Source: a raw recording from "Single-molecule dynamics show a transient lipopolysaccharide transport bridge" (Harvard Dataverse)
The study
The authors use single-molecule TIRF microscopy, which lights only the side of each cell next to the coverslip, to follow dye-labelled subunits (LptA to LptE) of the machine that carries lipopolysaccharide (LPS) from the inner to the outer membrane of bacteria. The cells are inferred to be live Escherichia coli.

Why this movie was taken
It is one of many recordings made to measure how long spots last, in several subunits and conditions; it was not chosen for what it shows. Here cells are untreated and no stimulus is recorded. Grey is LptA, the periplasmic subunit; tag, exact dye and exposure are unknown. There is one panel, without cell outlines. It shows 150 frames, 0.50 s apart (0 to 74.8 s), the start of a 200 s recording. The view is a spot-rich 30.7 µm square cropped from an 82 µm field, at 0.080 µm per pixel after twofold enlargement. It was lightly smoothed, a static background was subtracted and contrast was fixed, without bleach or drift correction. Spots are diffraction-limited; they can also vanish by bleaching, blinking or leaving the lit zone, and some may be dye on the glass. Brightness and spot counts cannot be compared between movies.

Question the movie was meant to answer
How long do individual LptA spots stay visible and in place in untreated cells?

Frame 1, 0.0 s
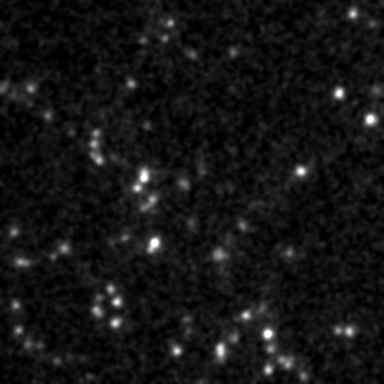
The system is the lipopolysaccharide (LPS) export machinery of live *E. coli*, seen through LptA. In work on this pathway, the ATPase LptB drives LPS out of the inner membrane with LptF, LptG and LptC. LptA then joins LptC to LptD, forming a protein bridge along which LPS slides across the aqueous periplasm to LptD/LptE, which insert it into the outer leaflet. A free LptA should diffuse through the periplasm too fast to form a sharp image, whereas one docked in a bridge should be held nearly still. Spot lifetime therefore probes how long LptA stays bound, although bleaching, blinking or leaving the lit zone can cut it short.

At the start, a subset of labelled LptA already appears as discrete, compact spots, which suggests molecules confined during the exposure, though one frame cannot show how long they stay. Several spots form short chains or groups 2 to 4 µm across, including a ring of about five, as expected if one or a few rod-shaped cells carry several separate LptA sites. Dim, broader patches may be moving or deeper molecules. The brightest spots could hold several LptA copies, and isolated ones could be dye on the glass. Bridges, if present, cannot be identified from LptA alone.

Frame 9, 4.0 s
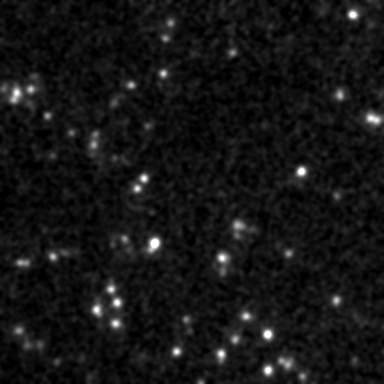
LptA falls into at least two kinetic groups in these first 4 s: molecules held in place throughout, and molecules that stop only briefly. Four members of the ring, the close pair above the brightest site and several isolated spots stay put, as expected for LptA docked in a bridge, although immobile dye on glass would look the same.

Other sites turn over within seconds. Below the pair, a bright spot at 0.5 s has dimmed by 1.5 s and is gone by 3.5 s. Beside the pair, a dim patch gives way to a sharp spot at 1.5 to 2.0 s that is lost by 2.5 s. Another broad patch fades, then a compact spot appears there at 4.0 s. Such blur-to-spot changes are probably diffusing LptA being captured, perhaps in failed or short-lived dockings.

New spots, including one lasting from 0.5 s onward, cannot come from bleaching, but blinking or entry into the lit zone could produce them. Losses remain ambiguous between unbinding and dye loss.

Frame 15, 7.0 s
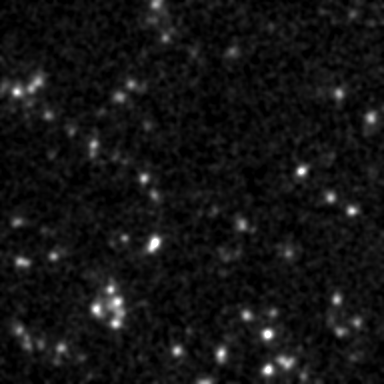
LptA keeps exchanging at some sites while others hold for the whole 3 s, so the two kinetic groups persist. The four ring members and the brightest site stay in place, and a dip shared by several steady spots at 5.0 s then reverses, so it is probably a focus change rather than unbinding.

Right of the brightest site, a dim LptA spot has held its place since the start. Beside it, about 0.3 µm away, signal sharpens into one intense spot at 4.5 s and is lost by 5.0 s, and a weaker brightening follows at 6.5 to 7.0 s. This fits mobile LptA stopping for about half a second next to a site that is already occupied, though changes in depth could mimic it. Just below, the spot that was bright at 4.0 s is gone by 5.0 s, leaving faint, shifting signal.

Longer-lived sites also end: one member of the close pair vanishes between 6.0 and 6.5 s. A neighbouring spot was already present at 6.0 s, so this is not a simple hop. Two other LptA spots, sharp by 6.0 s, remain at 7.0 s, perhaps new dockings.

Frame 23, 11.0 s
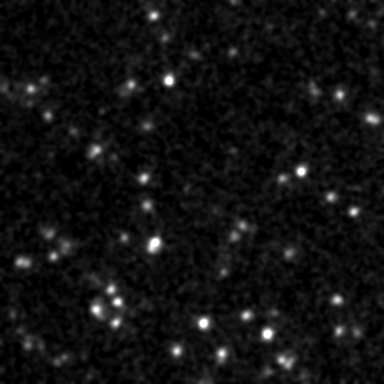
LptA continues to exchange against a stable background. The four ring members hold their places, as do the brightest site and several isolated spots, so these molecules have now stayed put for about 11 s, a minimum lifetime if each spot is one molecule.

Inside the ring, blurred LptA signal beside the right-hand members is replaced at 7.5 s by a compact central spot. It weakens briefly at 8.0 s but keeps nearly the same place until 10.0 s, becomes diffuse by 10.5 s and is gone at 11.0 s. Ending in a blur favours release into diffusion over bleaching, so this was probably a short-lived docking of 2 to 3 s. In the central cluster below the middle of the field, another spot holds from 8.0 to 10.5 s before blurring.

Two bright LptA spots also arrive, weak at 8.5 s, intense by 9.0 s and still present at 11.0 s. The upper one follows blurred signal about 0.9 µm away at 8.0 s, as expected for capture of a mobile copy. The lower one appears on dark ground, so dye landing on glass or recovering from a dark state is as likely.

Conversely, a bright spot near the lower edge of the field disappears between 8.0 and 8.5 s, with no visible trail to separate unbinding from bleaching.

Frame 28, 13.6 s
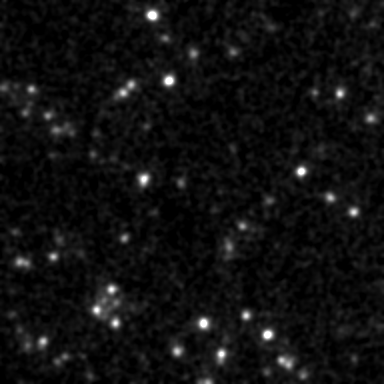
Two long-held LptA sites end in this interval, so even the stable group turns over within tens of seconds. The brightest site, in place since the start, dims at 12.6 s and is gone by 13.1 s. This stepwise loss would suit a site with several LptA copies, but no blur is left behind, so bleaching explains it as well as unbinding. One right-hand ring member, still bright at 13.1 s, is replaced at 13.6 s by faint, patchy signal inside the ring. That could be released LptA diffusing in the same cell, although some patchiness was already there at 13.1 s.

Clearer evidence of release comes from the site up and to the left of the lost bright one: its LptA spot holds until 12.6 s, becomes a streak at 13.1 s and has almost faded at 13.6 s. Capture continues too, as a second LptA spot forms at 12.6 s beside a steady one, where blurred signal lay at 11.0 s, and both remain. The other three ring members stay put, now for over 13 s.

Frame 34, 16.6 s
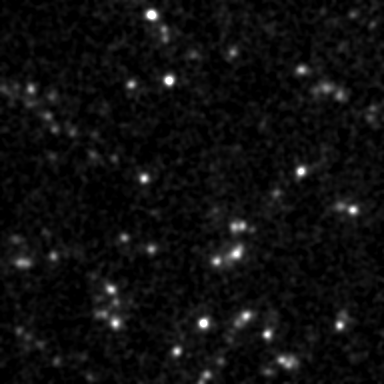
LptA still switches between diffusing and stopping, most clearly in the central cluster below the middle of the field. Signal there is spread over 1 to 2 µm at 14.1 to 14.6 s, condenses into one bright spot at 15.6 s, blurs by 16.1 s, then forms a streak and a separate compact spot. Probably the same few molecules are being briefly captured and released inside one cell, though exchange with deeper LptA is possible.

One LptA docking is timed at both ends: a spot beside the bright site right of centre arrives by 14.6 s, stays put through 16.1 s and is gone at 16.6 s, about 2 s. The lower of two close spots up and left of centre, caught only at 12.6 s, shifts about 0.7 µm at 14.1 s and then vanishes, which favours release over bleaching.

Among longer holds, the ring's left member, steady through 15.6 s, gives way to a faint smear. Two bright original members remain beyond 16 s, with a dim remnant where the right-hand one was lost. At the former brightest site, only the fainter of its two lobes relights, at 14.1 s, and stays; this fits one blinking copy or swift replacement at a fixed partner.

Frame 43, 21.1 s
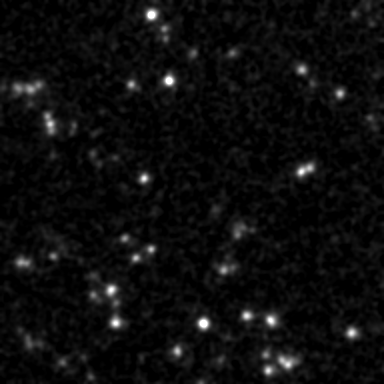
LptA passes through the whole cycle of holding, release and renewed holding, which argues that many of these losses are not bleaching. Toward the lower right, an LptA spot held at 17.1 s has become a diffuse patch by 18.1 s. By 19.1 s a compact spot sits about 1 µm from the old site, and it stays through 21.1 s. This is probably one molecule released and recaptured in the same cell, though exchange with another copy is possible.

Below a steady isolated spot left of centre, LptA stops by 19.1 s, holds at 19.6 s, blurs at 20.1 s and is gone by 21.1 s, a docking under 3 s that ends in diffusion. In the central cluster, several bright spots disperse by 18.1 s; one re-forms near an earlier site at 19.1 s, then is lost after 20.1 s.

Other holds are longer: a neighbour beside the bright site right of centre persists from 18.1 s onward, and the two remaining ring members have now lasted 21 s.

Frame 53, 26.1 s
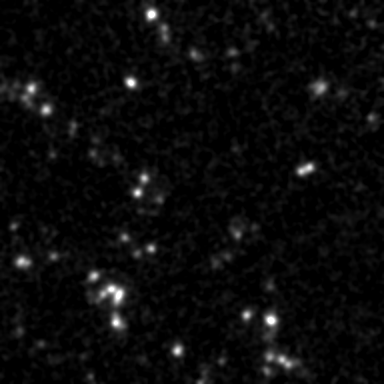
LptA moves between held and diffusing states at many separate sites. Toward the upper right, a compact spot held since 15.1 s is gone by 23.1 s, and a second fades between 24.1 and 25.6 s; diffuse signal follows at 25.1 s and gathers into a broad spot between the old positions at 26.1 s. Released LptA lingering in the same cell would explain this, though fresh copies could too.

In the central cluster, LptA becomes compact at 23.6 s, holds brightly at 24.1 to 24.6 s and is blurred again by 25.1 s, a stop of 1 to 1.5 s that is probably too short for a stable bridge. Below the steady isolated spot left of centre, LptA halts at 25.6 s within about 0.4 µm of the close pair's lost lower member, perhaps at the same docking partner. The lower-left cluster gains several bright spots by 26.1 s, from new captures or LptA entering the lit zone.

The two bright spots that arrived together at 8.5 s also end, the upper by 22.6 s and the lower-centre one by 25.6 s. Each drops within about a second from steady brightness and leaves no trail, so bleaching or unbinding fits. The neighbour beside the bright site right of centre has now held for 8 s.

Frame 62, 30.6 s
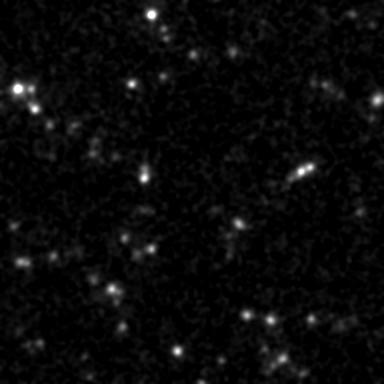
LptA is caught out of diffusion at one site while one of the longest holds ends at another. Toward the upper right, the broad LptA patch of 26.1 s condenses by 27.1 s into a compact spot that keeps its place and brightness through 29.1 s. By 30.1 s it has fallen to a dim spot in the same place, so one of several copies probably left or bleached after a bright hold of 2 to 3 s.

The ring's lowest member, steady since the start, vanishes between 29.6 and 30.1 s without a trail. LptA, or a series of copies, had occupied that point for 30 s, and bleaching or unbinding would end it alike; only the top member keeps its original brightness.

Some sites are reused. In the central cluster, LptA stops at 29.1 s, is only a faint streak at 30.1 s and is back within about 0.2 µm at 30.6 s, as expected if a fixed docking partner remained, though blinking could look similar.

Left of centre, the lower spot gives way to two close spots at 27.1 s. They separate, one fades, and the other brightens at 28.6 s and is gone by 29.1 s as their upper neighbour brightens, perhaps by recapture. Right of centre, the bright site's neighbour has held for over 12 s.

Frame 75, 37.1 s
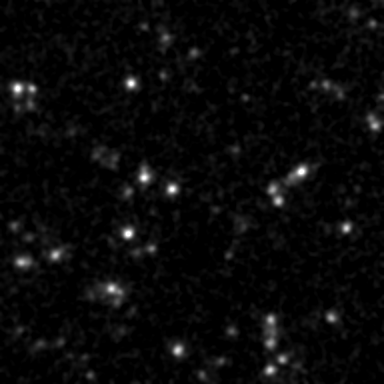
LptA repeatedly stops at the same few places along what is probably one rod-shaped cell. In the central cluster, the spot of 30.6 s is replaced by one about 1 µm away at 31.6 s, where signal remains in varying strength through 35.1 s. At 36.1 s LptA is held again within about 0.2 µm of its 30.6 s place, then blurs by 36.6 s. The return strengthens the case for a fixed docking partner, although blinking and fresh copies remain possible.

Longer captures begin elsewhere. Left of centre, blurred LptA sharpens by 32.1 s and then holds for at least 5 s. Below the bright pair right of centre, LptA stops at 34.1 s, is missing at 34.6 s, returns faintly about 0.2 µm away at 35.1 s and holds from 35.6 s, with a second spot beside it by 37.1 s. That gap could be blinking, or release and recapture at one site.

The bright site's neighbour, crowded against it from 33.6 s, is no longer distinct by 36.6 s, ending a hold of roughly 18 s. The bright top spot, intense since 12.6 s, is lost between 33.1 and 33.6 s, and a lower-right spot present from the start ends between 34.6 and 35.1 s. Neither leaves a clear trail, so bleaching or unbinding fits.

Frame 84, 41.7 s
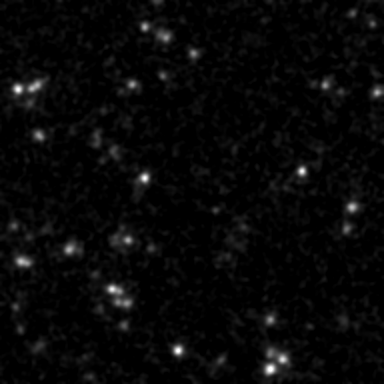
LptA leaves several holds within about a second, and some molecules seem to dock again elsewhere in the same cell. Left of centre, a bright spot gives way by 38.2 s to weaker spots spread toward its steady upper-left neighbour. By 38.7 s LptA is held beside that neighbour, then fades after 39.2 s, a stop of about 1 s. The whole sequence spans about 2.6 µm, so release and recapture along one cell is likely, though exchange of copies is possible. Lower down, the LptA captured at 32.1 s vanishes between 37.6 and 38.2 s with no clear trail, a hold of about 6 s timed at both ends.

Right of centre, the two LptA spots below the bright site are gone by 38.2 s, when one appears about 1.3 µm from the nearer of them. It lasts only to 38.7 s before blurring; the bright site itself holds. At the lower left, LptA shifts just over 1 µm between 39.2 and 40.2 s and is held again to 41.7 s.

In the central cluster, LptA stays mostly diffuse apart from brief stops before 39 s. An isolated upper-left spot brightens only around 37.1 s and is back at its earlier level by 38.2 s, as if a second copy paused there for less than a second.

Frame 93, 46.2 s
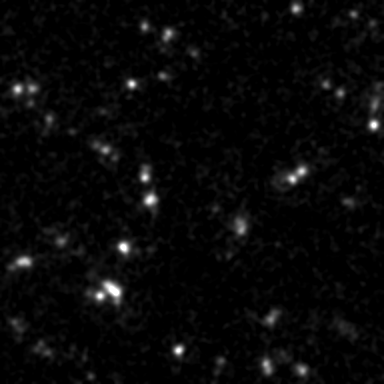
LptA captures outnumber clear losses here, and several follow signal that was first diffuse, as expected if mobile periplasmic molecules are being arrested. Below the steady isolated spot left of centre, LptA is a faint haze at 44.2 s, compact by 45.2 s and bright at 46.2 s. Farther down, a spot spreads by 43.2 s, LptA stops for a single frame at 43.7 s, and after more blur one sharp spot stands about 0.7 µm from the original position by 45.7 s. The central cluster condenses by 44.2 s into two spots 3 µm apart; one is lost within 0.5 s, while the other brightens and then blurs by 46.2 s, a hold of roughly 2 s.

At the right edge, a held spot gives way to streaky LptA by 42.2 s, and a new stop about 2.7 µm away lasts from 44.2 s, perhaps recapture along one cell.

The long-lived bright site right of centre dims to about half between 44.2 and 45.2 s while other spots stay bright, then recovers by 46.2 s without ever disappearing. One of several copies blinking, or being swiftly replaced at a fixed partner, fits better than a focus change, so its long hold may not be one uninterrupted binding.

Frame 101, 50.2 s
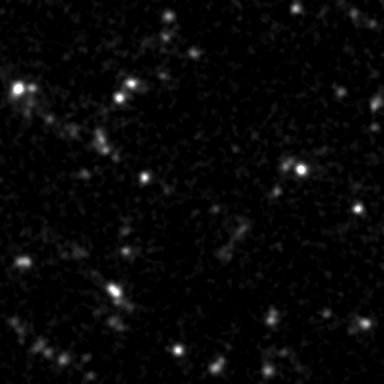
LptA gathers at particular sites and then disperses, with several holds ending in motion. Left of centre, the bright lower spot dims at 46.7 s. By 47.7 s LptA is stopped within about 0.7 µm of its steady upper neighbour, then it blurs at 48.2 s and is gone at 48.7 s. Farther down, a second spot appears at 46.7 s beside the one sharp at 46.2 s, and the pair appears single again by 48.7 s. The remaining spot becomes a streak at 49.7 s and is weak at 50.2 s, so release explains its ending better than bleaching.

The lower-left cluster shows release most directly: an LptA spot bright through 48.7 s turns at 49.2 s into a curved streak about 2 µm long and has faded at 49.7 s, a hold of about 3 s. The curve probably traces the periplasm of one cell. The central cluster condenses at 48.2 s and stays compact through 49.7 s, but is only a faint haze about 3 µm long by 50.2 s.

Right of centre, the bright site brightens by 48.2 s and stays so, perhaps because another copy joined. LptA near it stops about 2.5 µm away at 47.2 s and is still there, weakening, at 50.2 s. Below and to its right, LptA sharpens, blurs and settles again about 0.7 µm away from 48.7 s, probably by recapture.

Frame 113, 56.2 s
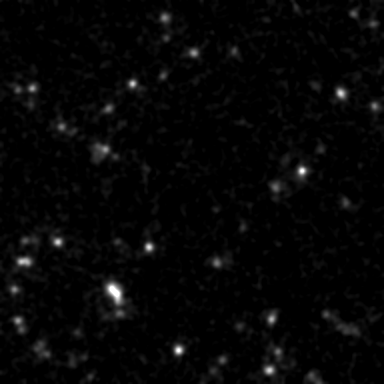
LptA ends one of its longest holds in this interval, and others finish more visibly by release. Left of centre, the steady isolated spot had kept one place and nearly one brightness since the start. It gains a close companion at 55.2 s; by 55.7 s the companion is gone and a weak spot stands about 2 µm away, and at 56.2 s the old spot is lost in a single step. More than 55 s of occupancy ended within half a second, so bleaching or unbinding fits. If one dye lasted that long, bleaching alone is a poor explanation for stops of a few seconds.

Farther up, an LptA spot caught at 50.2 s holds for about 4 s, broadens by 54.2 s and fades, and a weak spot stands about 1.3 µm away at 56.2 s, as expected from release and recapture. By contrast, the brightest far-left site drops to a weak spot in place by 53.2 s, so one of several copies probably bleached or left.

New holds also form: toward the lower left, LptA stops by 51.2 s and stays for at least 5 s.

Right of centre, a weak spot nearly 3 µm from the bright site brightens at 50.7 s while that site is still bright. The site dims only at 51.2 s, and both changes reverse by 52.2 s. This offset argues against one copy simply changing places.

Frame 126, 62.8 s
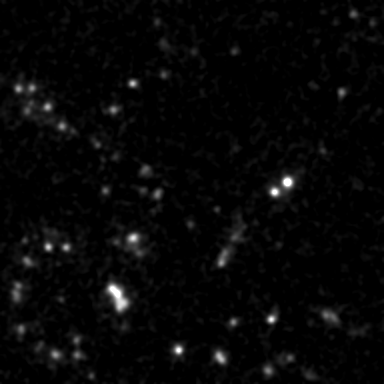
LptA leaves a very persistent docking site and stops again nearby, so even a long hold seems to end in movement rather than bleaching. Right of centre, LptA stops beside the bright site at 57.7 s as that site weakens, and at 58.7 to 59.2 s it is compact about 2.5 µm away while the old site empties. After a blur at 59.7 s, an intense spot holds from 60.2 s about 1.4 µm from the old site, and a second joins it by 62.2 s. Release and recapture along one cell is likely, though the greater brightness suggests that fresh copies contribute.

The central cluster shows capture and release: diffuse LptA sharpens by 60.7 s, is compact and bright at 61.7 to 62.2 s, then spreads into a streak about 4 µm long by 62.8 s, probably tracing the periplasm of a rod-shaped cell or two in line. Below left of centre, LptA held at 56.2 s becomes a haze, stops briefly at 59.2 s and is held elsewhere at 62.8 s.

The upper-right spot fades by 56.7 s and returns in place, dimmer, by 59.7 s, fitting reuse of a fixed partner or blinking. The isolated lower-centre spot never moves; it could be bridged LptA or dye on glass.

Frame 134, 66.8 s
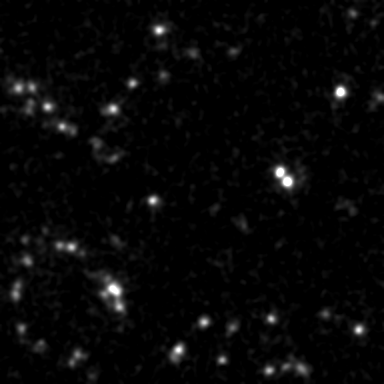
LptA repeatedly changes stopping place within short stretches, as expected if mobile periplasmic copies are released and caught again at other docking partners. Right of centre, the intense LptA spot has held since 60.2 s, but its companion is gone by 63.8 s; from 65.3 s LptA gathers on the other side and settles about 1 µm from the steady spot. The central cluster only diffuses and weakens.

At the lower centre, one spot vanishes by 63.8 s as another lights up about 2.3 µm away, is brightest from 64.3 to 66.3 s and dims at 66.8 s as blurred signal returns near the old place. The timing suggests a hop within one cell. However, the new spot lies within about 0.1 µm of the bright one lost at 25.6 s, so a dye on the glass relighting is just as likely.

A new hold starts at the top by 63.8 s, and left of centre LptA stops at 66.8 s. Toward the upper right, a weak spot at a previously used site brightens strongly at 66.3 to 66.8 s, perhaps as more copies join.

The isolated lower-centre spot becomes double-lobed by 66.3 s, perhaps by capture of another copy, which makes dye on bare glass somewhat less likely.

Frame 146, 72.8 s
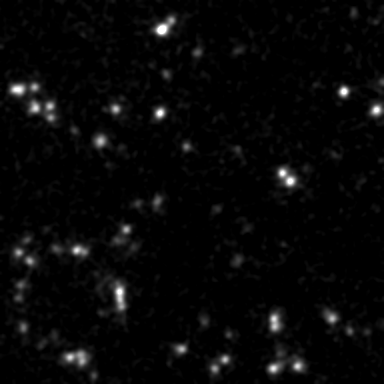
LptA clusters its stops around sites that are already occupied, as expected if one cell carries several docking partners that catch passing copies. Right of centre, the two close LptA spots hold for the whole 6 s, one of them since 60.2 s. Two more spots join them by 69.8 s, one of them on the place of the long-lived site that emptied by 59.2 s; that one gives way to streaky signal at 70.3 s, the other is lost after 70.8 s, a new flanking stop appears at 71.8 s, and only the pair remains at 72.8 s. These extra holds last about 0.5 to 2 s, too brief for bleaching to be the simplest cause.

Left of centre, a spot steady since 66.8 s gains a companion about 1.5 µm away by 69.8 s; one second later both have given way to blurred LptA, which favours release. Above them, an arc of diffuse LptA, mobile since 66.8 s, condenses into one spot by 72.3 s. At the right edge, a hazy patch sharpens by 67.8 s and then holds for at least 5 s.

In the upper left-centre, a bright isolated spot lights up between 71.8 and 72.3 s on dark ground, with no diffuse signal before it, so it could be dye landing on the glass. The roughly 0.2 µm shift shared by steady spots from 72.3 s is not LptA motion.

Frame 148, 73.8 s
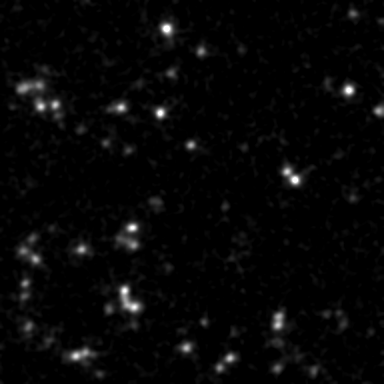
LptA's steady spots nearly all shift together by about 0.4 µm in this one second, including the pair right of centre, held through the shift. Two spots stay put: the isolated one in the upper left-centre, which lit up only at 72.3 s, and a dim one at the lower centre, on a place that was also lit from 8.5 to 25 s. Stage drift would have carried dye on the glass along with the cells, and a camera artefact would not normally switch on late or be as broad as the other spots. The cells therefore probably slid over the coverslip, and these two are probably dye on the glass whose lifetimes should not count as LptA binding. The long-lived lower-centre spot travels with the rest, so it is probably attached to a cell.

After allowing for the shift, LptA leaves several sites by dispersing. Toward the lower right, a compact spot becomes a streak at 73.3 s and a faint arc at 73.8 s, while two bright spots below it scatter into weaker ones. Release fits better than bleaching. Conversely, at the lower left, a bright spot stands beside the foot of an elongated pair by 73.8 s, probably a new capture.

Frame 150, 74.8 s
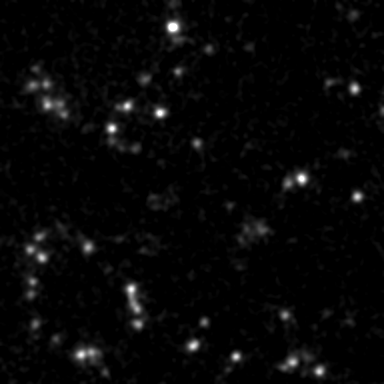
LptA leaves one site abruptly while being caught at others, after allowing for a further shared shift of about 0.5 µm. Left of centre, a bright spot and the elongated signal below it are both replaced by a wide, faint haze at 74.3 s, fainter still at 74.8 s. At least two copies probably began diffusing within half a second; simultaneous bleaching would not leave this haze, though a local change in depth might.

In the pair right of centre, the brighter LptA member holds, but its partner is replaced by 74.3 s by a spot about 1 µm away, fitting recapture or exchange. Below and to the right, faint LptA sharpens by 74.3 s and stays. Left of centre, weak signal condenses into a bright spot at 74.8 s, beside an arc of mobile LptA. The central cluster regains diffuse signal without stopping.

The upper left-centre spot and the dim lower-centre one again ignore the shift, which strengthens the case that cells are sliding past dye on the glass. The spots that move with the cells need drift correction before lifetimes can be measured.

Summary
LptA is the periplasmic link in the LPS export machine. In work on this pathway, LptA bridges LptC at the inner membrane to LptD at the outer membrane, so LPS can cross the periplasm (PMC8727689). Here LptA switched repeatedly between diffuse, probably freely moving signal and compact, held spots that probably include docked molecules.

Many stops lasted 1 to 3 s, such as that inside the ring (7.5 to 10.0 s) and one right of centre (14.6 to 16.1 s). Other sites stayed occupied far longer. Ring members lasted to 13.1, 15.6 and 29.6 s, and the top one throughout. A spot left of centre held from the start to 55.7 s and ended in one step. The bright site right of centre lasted until about 58 s, with a dip to half brightness near 44.7 s; its LptA was then probably recaptured 1.4 µm away, where a spot held from 60.2 s to the end.

Compact spots became fewer over the first 40 s, and overall signal fell by about two thirds. Other LptA recordings and one of LptC lose a similar share of signal, so bleaching, rather than less docking, is the likely cause. From 72.3 s nearly all spots shifted together, by about 1.2 µm in total, probably because the cells slid.

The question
The movie answers partly. Among spots seen to start and end, about half were compact for a single frame and roughly one in eight lasted over 4 s, though blinking and noise split some holds. The longest continuous occupancies reach 30 to 75 s. These belong to sites, perhaps with several or successive copies.

The best-timed holds are at 14.6 to 16.1, 15.1 to 22.6 and 32.1 to 37.6 s. Holds ending in blur favour release; those vanishing without a trail could be bleaching or blinking. Holds open at either end give only minimum durations. The lower-centre spot, held throughout, moved with the cells, so it is probably not on bare glass. Two spots that did not move (one seen at 8.5 to 25.1 s and again from 63.8 s, one from 72.3 s) are probably dye on glass and should be left out. Brief compact spots are also common in an LptC recording, so a short stop alone does not identify a bridge. A mean binding time needs drift-corrected tracking, a bleaching control and many movies.

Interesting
1. In the central cluster, a dim LptA spot held to about 17.6 s, and LptA stopped again within about 0.4 µm of it at 23.1, 29.1, 30.6, 36.1 and 44.7 s. A docking partner may outlast each LptA visit, so bridges could be repaired by exchange. Confidence is moderate, because blinking or the cell's shape could mimic return. Two-colour imaging with LptC or LptD, plus a blinking control in fixed cells, would test this.

2. Two neighbouring signals became haze within half a second (74.3 s). Several LptA copies may share one assembly and leave together, or a local focus change may be responsible. Confidence is low. Faster imaging with a membrane marker, and counting bleaching steps per spot, could separate these.

3. LptA often stopped about 1 to 3 µm from a site just vacated (17.1 to 19.1 s; 39.2 to 40.2 s; 58.2 to 60.2 s), and some holds visibly dissolved into streaks (49.2 s). Rapid recapture in the same cell would suggest free docking sites are available. Confidence is moderate that mobile copies are recaptured, low that each is the same molecule. Sparse labelling with cell outlines, and depletion of LptC or LptD, would test it.

